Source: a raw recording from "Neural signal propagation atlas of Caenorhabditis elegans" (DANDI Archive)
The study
The authors stimulate single head neurons one at a time in immobilized but awake worms while imaging calcium across the head, to map how activity passes between neurons and compare this with the anatomical wiring.

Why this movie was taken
It is a 59 s excerpt of one of many such recordings, not chosen for what it shows. Worm 39 is an L4 of wild-type background (AML462). Its neurons express nuclear GCaMP6s (brighter = more calcium) and the light-activated actuator GUR-3/PRDX-2. Small spots are neuronal nuclei; much larger blobs are probably not neurons. Left: fluorescence. Right: change from the first 7 s, orange up, blue down, saturating at ±100%, each frame averaged with the one before. Two-photon pulses: 7.4 to 7.9 s aimed at neuron BAGL (29% from left, 53% from top of each panel) and 38.2 to 38.7 s at an unidentified neuron (21%, 42%). A ring marks the aim from 3 s before a pulse, red during it. Each frame is a maximum projection of about 25 planes, 2 per second, so depth is lost. Motion and bleaching are uncorrected: movement gives paired orange and blue edges, and a flash only during a pulse may be laser artefact. Scale not recorded; the view may be rotated or mirrored.

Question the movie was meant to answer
Does calcium change in the targeted neuron or in other neurons after each pulse, and if so where, when and in which direction?

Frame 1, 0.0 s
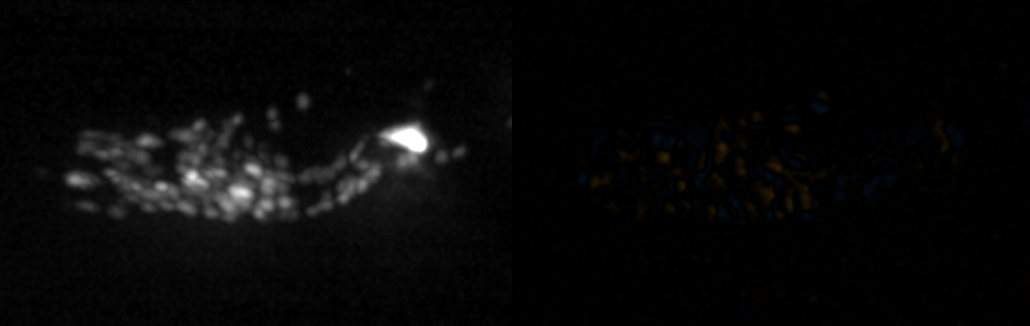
The worm's head nervous system is awake but held still. Its neurons crowd into ganglia around the pharynx and nerve ring, and each one's calcium is read from GCaMP6s in its nucleus. The nose probably lies toward the end with the loose rows of nuclei, and the thin chain at the other end probably leads back toward the ventral cord. The very large, saturated body beside that chain is probably not a neuron.

Worm neurons mostly signal with graded voltage changes. Depolarization opens calcium channels, and activity spreads through chemical synapses, gap junctions and diffusing neuropeptides. Light acting on GUR-3/PRDX-2 should depolarize one chosen cell. The first target, BAGL, is known from other work to sense carbon dioxide and falling oxygen, and to release glutamate and peptides such as FLP-17. The test is whether its calcium rises and whether partners then rise or fall.

For now the network is at its unstimulated baseline. Nuclei differ in brightness, which mixes reporter expression with resting calcium, so a bright cell is not necessarily an active one. Changes from the baseline average are faint and scattered in both directions, consistent with small spontaneous fluctuations and slight movement, with no coordinated event across the ganglia.

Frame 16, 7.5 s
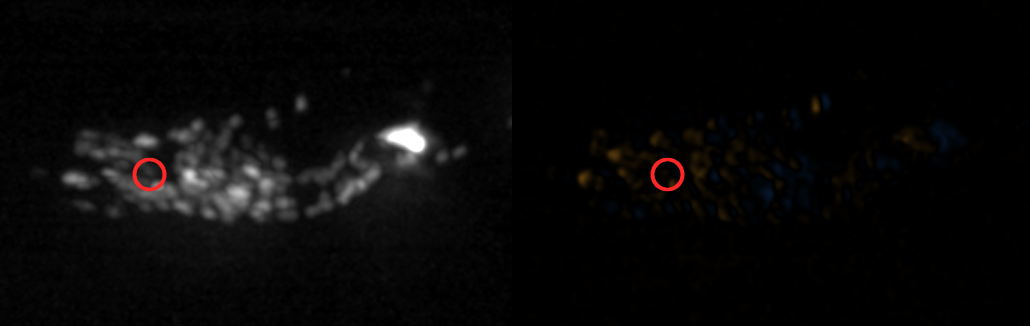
The light pulse has just begun on BAGL, and no calcium response is visible yet: the nucleus inside the ring is dim and close to baseline. That is expected this early. GUR-3/PRDX-2 must first turn light into depolarization, calcium must enter and reach the nucleus, and GCaMP6s itself takes a few hundred milliseconds to brighten.

The network was not wholly quiet before the pulse. The head has been creeping noseward since the start, by roughly a fifth of a nuclear width, and most paired gains and losses come from that. With the creep allowed for, two nuclei noseward of BAGL still brighten from about 4.5 to 5 s: a dim one by nearly half and a bright one by about a quarter. A bright nucleus farther back in the ganglion has begun to dim, by about a tenth. These changes precede the light, so BAGL cannot have caused them. They are probably spontaneous activity, although a small change in depth could contribute. Any partner response will have to be judged against this moving baseline.

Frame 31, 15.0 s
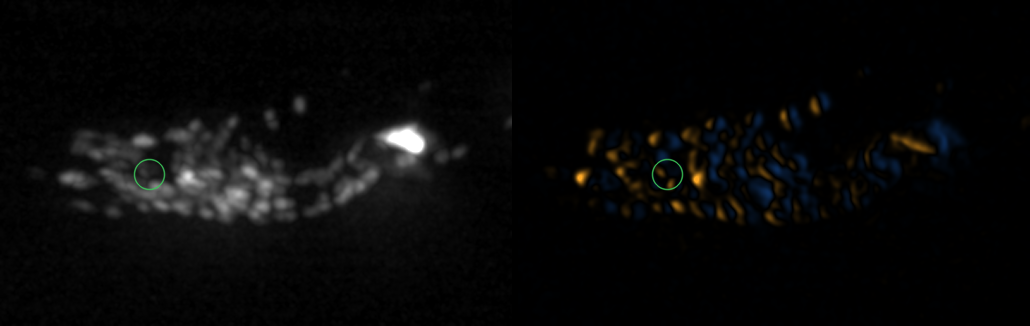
BAGL probably does respond. The dim nucleus nearest the aim point stays at baseline until about 10 s, brightens from about 10.5 s, three seconds after the pulse began, and holds a gain of roughly 40% to 15.0 s. The dark gap and cells immediately around it do not brighten, and allowing for the noseward creep of the head does not remove the gain, so drift is a poor explanation. A delay of seconds and a slow plateau would suit light acting through GUR-3/PRDX-2 and graded depolarization, though a small change in depth cannot be excluded.

The strong gain at the nucleus just behind BAGL is not a response: followed as it moves, this bright cell keeps a steady level, and its leading edge simply slides into a dark gap. A better partner candidate is a nucleus on the near margin of the ganglion, beside BAGL, which rises from about 9 to 10 s and is up by about half at 15.0 s. It starts about as early as BAGL's own visible rise, so it could be driven or merely coincident. The bright nucleus farther back has now lost about 30%, but its fall began before the pulse, which argues against inhibition by BAGL.

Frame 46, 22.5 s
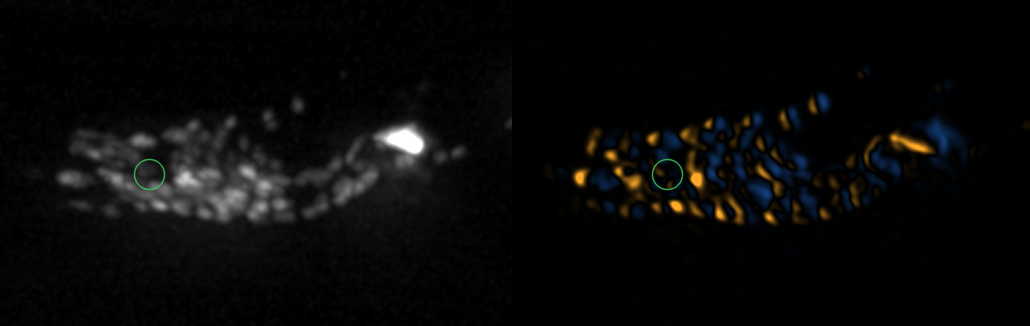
BAGL's probable response peaks and begins to decline. The nucleus at the aim point reaches its highest level at about 18.5 to 19 s, some 60 to 70% above baseline, and has lost a good part of that by 22.5 s. A rise and fall over about ten seconds, while its surroundings stay level, is more like a calcium transient than drift.

Other neurons are active too, without a synchronized event. The nucleus on the near margin of the ganglion, beside BAGL, doubles its brightness by about 19 s and holds there. A nucleus just noseward of BAGL, which had barely begun to rise at 15.0 s, climbs steeply from about 17.5 s and is more than twice its baseline by 22.5 s. Both gains persist when head movement is allowed for. They may be partners recruited by BAGL, through graded synapses or slower peptides, or neurons switching level spontaneously; one trial cannot decide. The bright nucleus farther back keeps falling, now about 40% below baseline. The nucleus just behind BAGL still shows a strong gain on its leading edge, but its own brightness has not changed, so that gain is displacement.

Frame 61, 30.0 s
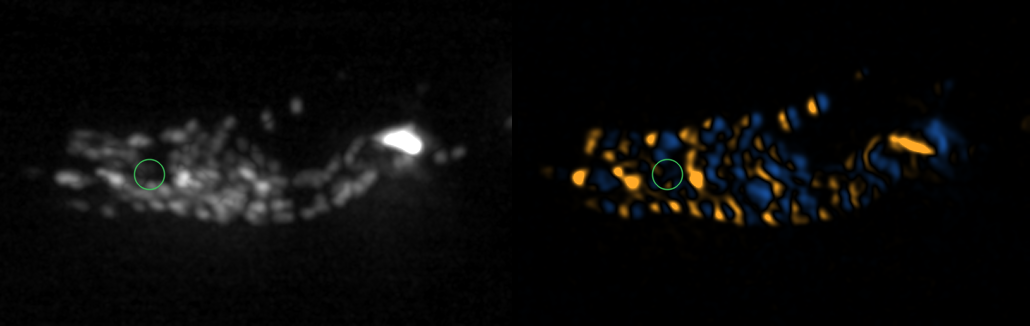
BAGL returns to its resting level: the nucleus at the aim point is back at baseline by about 26 s and stays there, completing a transient of roughly fifteen seconds. That is long for a half-second pulse but plausible for graded worm neurons and a slow actuator cascade.

The two active neighbours follow separate courses. The nucleus just noseward of BAGL climbs to about three times its baseline by 26 to 28 s and stays high, outlasting BAGL. The nucleus on the near margin of the ganglion holds at about double until about 28 s, then declines to some 60% above baseline by 30.0 s. Their different timing suggests each has its own dynamics rather than sharing one wave. The bright nucleus farther back has lost about half its signal, a slow fall that nearby steady nuclei do not share, so bleaching alone is unlikely.

The head has not settled. It keeps creeping noseward, by now more than half a nuclear width, and most near the nose, so the tissue is stretching slightly as well as shifting. The nucleus just behind BAGL stays steady in its own brightness; its apparent plateau is this displacement.

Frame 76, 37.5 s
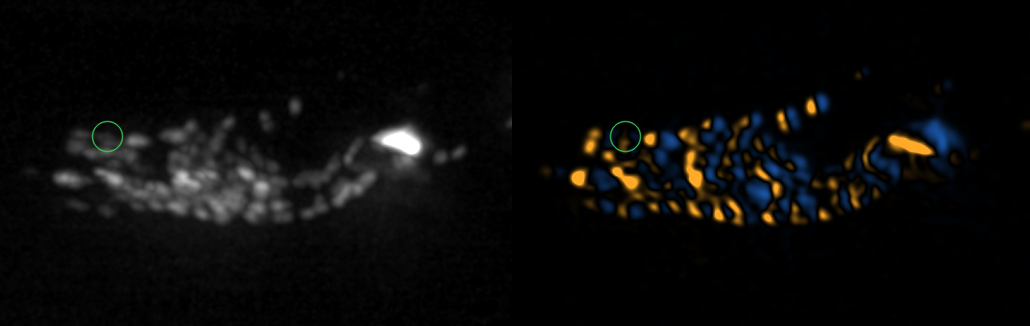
Activity in the cells near BAGL is subsiding, with no pulse delivered. The nucleus just noseward of BAGL has passed its peak and eases down from about 30 s, but remains well over twice its baseline, so its long plateau is probably raised calcium rather than displacement. The nucleus on the near margin of the ganglion continues to fall, reaching about a third above baseline. A noseward nucleus that had been raised since before BAGL's pulse drops back after about 36 s. BAGL itself rests slightly below its starting level. These staggered declines would suit neurons relaxing independently, and they mean the network is already changing before the next stimulus.

The second target, an unidentified neuron nearer the nose, is now marked but not yet stimulated. It is dim and close to baseline; the faint gain inside its ring comes mostly from continued noseward creep. The bright cell just behind it has strong edge gains from the same creep and has begun a small rise of its own. Evoked activity after 38.2 s must therefore be separated from both the creep and these existing trends.

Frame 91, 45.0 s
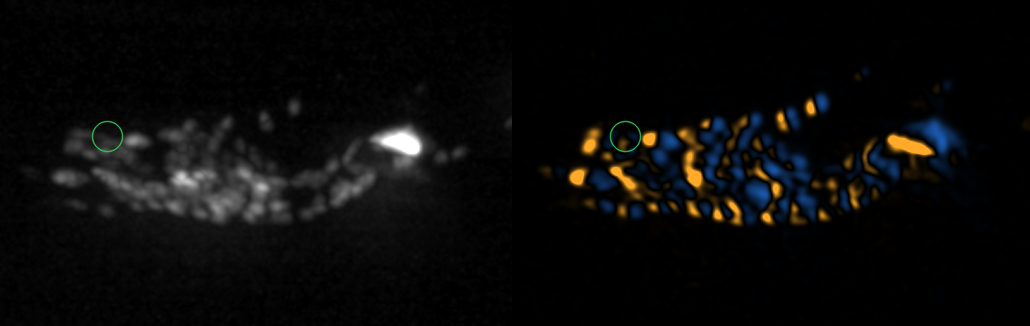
The second target shows no calcium rise in the six seconds after its pulse. It flares during the pulse, but a diffuse haze extends past the cell and both vanish by the next volume, as laser light would. The nucleus then sits about 15% below its earlier level until about 42 s and recovers by about 43 s; brief bleaching, inhibition or a small depth change could each explain so slight a dip.

The best candidate for a partner response is among the cells just noseward of the target. They stay level until about 39.5 s, step up at about 40.5 s, some two seconds after the pulse, and are about 30 to 40% brighter by 44 s. That delay would suit a slow actuator followed by synaptic or peptide signalling, but it is a single trial, and the target itself shows no matching rise.

The nucleus between this target and BAGL is not switched off by the pulse. It dips at 39.0 s together with several other nuclei, which points to depth sampling, and otherwise continues the smooth decline that began about 30 s. The bright cell just behind the target rises by about a fifth, a trend already under way beforehand. The head still creeps noseward.

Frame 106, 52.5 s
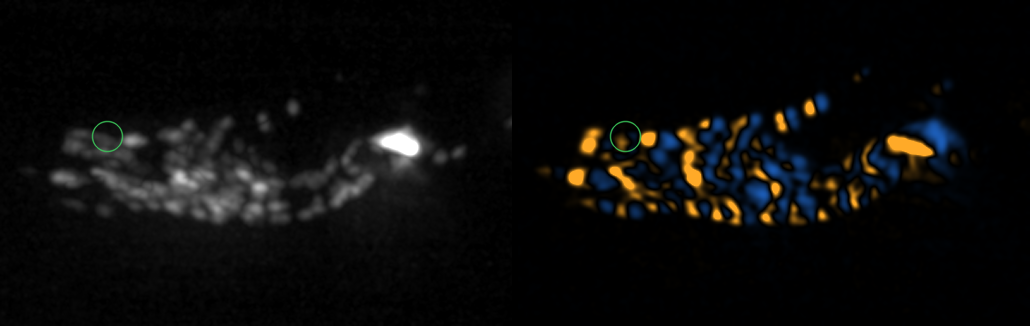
The second target begins to brighten late in this interval. It stays at baseline until about 50 s, then rises to about a quarter above it by 52.5 s, some 12 to 14 s after its pulse. The gain remains when the continuing noseward creep is allowed for. So long a delay makes direct GUR-3/PRDX-2 depolarization an unlikely cause; spontaneous activity or slow input from the network is more plausible.

The cells just noseward of the target stay raised, by about a quarter to a third, slightly below their level at 44 s. A brief synaptic effect would probably have faded by now. Lasting peptide action or a spontaneous switch between calcium levels could produce such a plateau, so persistence does not tie the change to the pulse. The bright cell just behind the target has continued its slow rise, to about 40% above baseline. The nucleus between the target and BAGL keeps declining, but is still clearly above where it started, as expected of a neuron relaxing slowly from a high state. With one pulse per target, chance coincidence cannot be separated from weak signalling.

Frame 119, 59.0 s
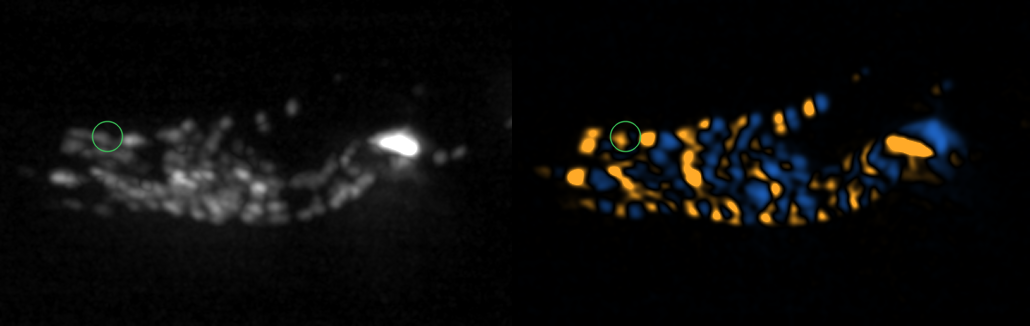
The second target continues to rise and more than doubles its starting brightness by 59.0 s, the strongest change in the head at this moment. The gain accelerates through the interval and sits on the nucleus itself, not on a moving edge, so a real calcium rise is likely. Direct GUR-3/PRDX-2 depolarization would be expected to raise calcium within seconds, and this rise is still building some 20 s after the pulse, so spontaneous activity or slow network input is more plausible than a direct response. The movie ends before it peaks.

The cells just noseward of the target are now losing their gain, falling to roughly 10 to 25% above baseline. The nucleus between the target and BAGL keeps relaxing, and the bright nucleus farther back in the ganglion stays about two thirds below its starting level. The nucleus just behind BAGL is unchanged in its own brightness, although the head has crept by about a nuclear width over the minute.

Of the two targets, only BAGL changed in reasonable time with its pulse. Repeated pulses, with each nucleus tracked through the creep, would be needed to confirm that response and to detect weak coupling.

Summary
The worm's head neurons compute mainly with graded voltage, passed on through synapses, gap junctions and peptides. Nuclear GCaMP6s reports the accompanying calcium, and GUR-3/PRDX-2 should let light depolarize one cell at a time. The head crept noseward throughout, most near the nose and by about a nuclear width in all, so many paired gains and losses are movement. With that allowed for, several single nuclei still changed. Two noseward nuclei brightened from about 5 s, and a bright nucleus farther back began a fall that reached about 65%, all before any pulse. BAGL, pulsed at 7.4 s, probably rose from about 10.5 s, peaked 60 to 70% up near 19 s and was back at baseline by about 26 s. A neighbour on the ganglion margin rose from 9 to 10 s, doubled by 19 s and then declined. A nucleus just noseward of BAGL tripled by 26 to 28 s and relaxed slowly from about 30 s. After the second pulse at 38.2 s, cells noseward of that target stepped up at about 40.5 s, but the target itself rose only from about 50 s. The nucleus just behind BAGL did not change; its apparent gain was displacement. No coordinated wave crossed the ganglia.

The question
The movie answers this in part. BAGL shows a probable upward response: at baseline at 7.5 s, raised at 15.0 s, falling at 22.5 s and gone by 30.0 s. The second target shows none: it flares with laser haze during the pulse, dips slightly, and rises so late (52.5 and 59.0 s) that a direct effect is unlikely. Possible partner changes are all upward: the marginal nucleus from 9 to 10 s, the nucleus noseward of BAGL from about 14 s (compare 15.0 with 30.0 s), and the cells noseward of the second target from about 40.5 s. The fall farther back began before BAGL's pulse, and the decline between the targets began before the second. None of the partner changes is securely tied to a pulse, because other nuclei change just as much without one.

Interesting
First, BAGL's rise begins about three seconds after the pulse and lasts about fifteen. In another recording of this dataset, the spot aimed at as AVEL also rises after about three seconds and fades over some twenty, whereas the one aimed at as ASHL stays flat, so a slow evoked response is plausible but not universal. My confidence is moderate, because the cell is dim and depth is lost. Repeated pulses, and worms lacking the actuator, would test it.

Second, the two neighbours of BAGL rise in sequence and outlast it. They could be driven through graded synapses or peptides, or switch spontaneously; the changes are fairly secure, the cause is not. Pulses repeated in *unc-31* mutants, in which neuropeptide release is defective (PMC11641209), would test for peptides.

Third, the second target more than doubles its brightness, but only from about 12 s after its pulse. This could be spontaneous or slow network input; confidence in a direct effect is low. Recordings with and without pulses would show whether the delay recurs.

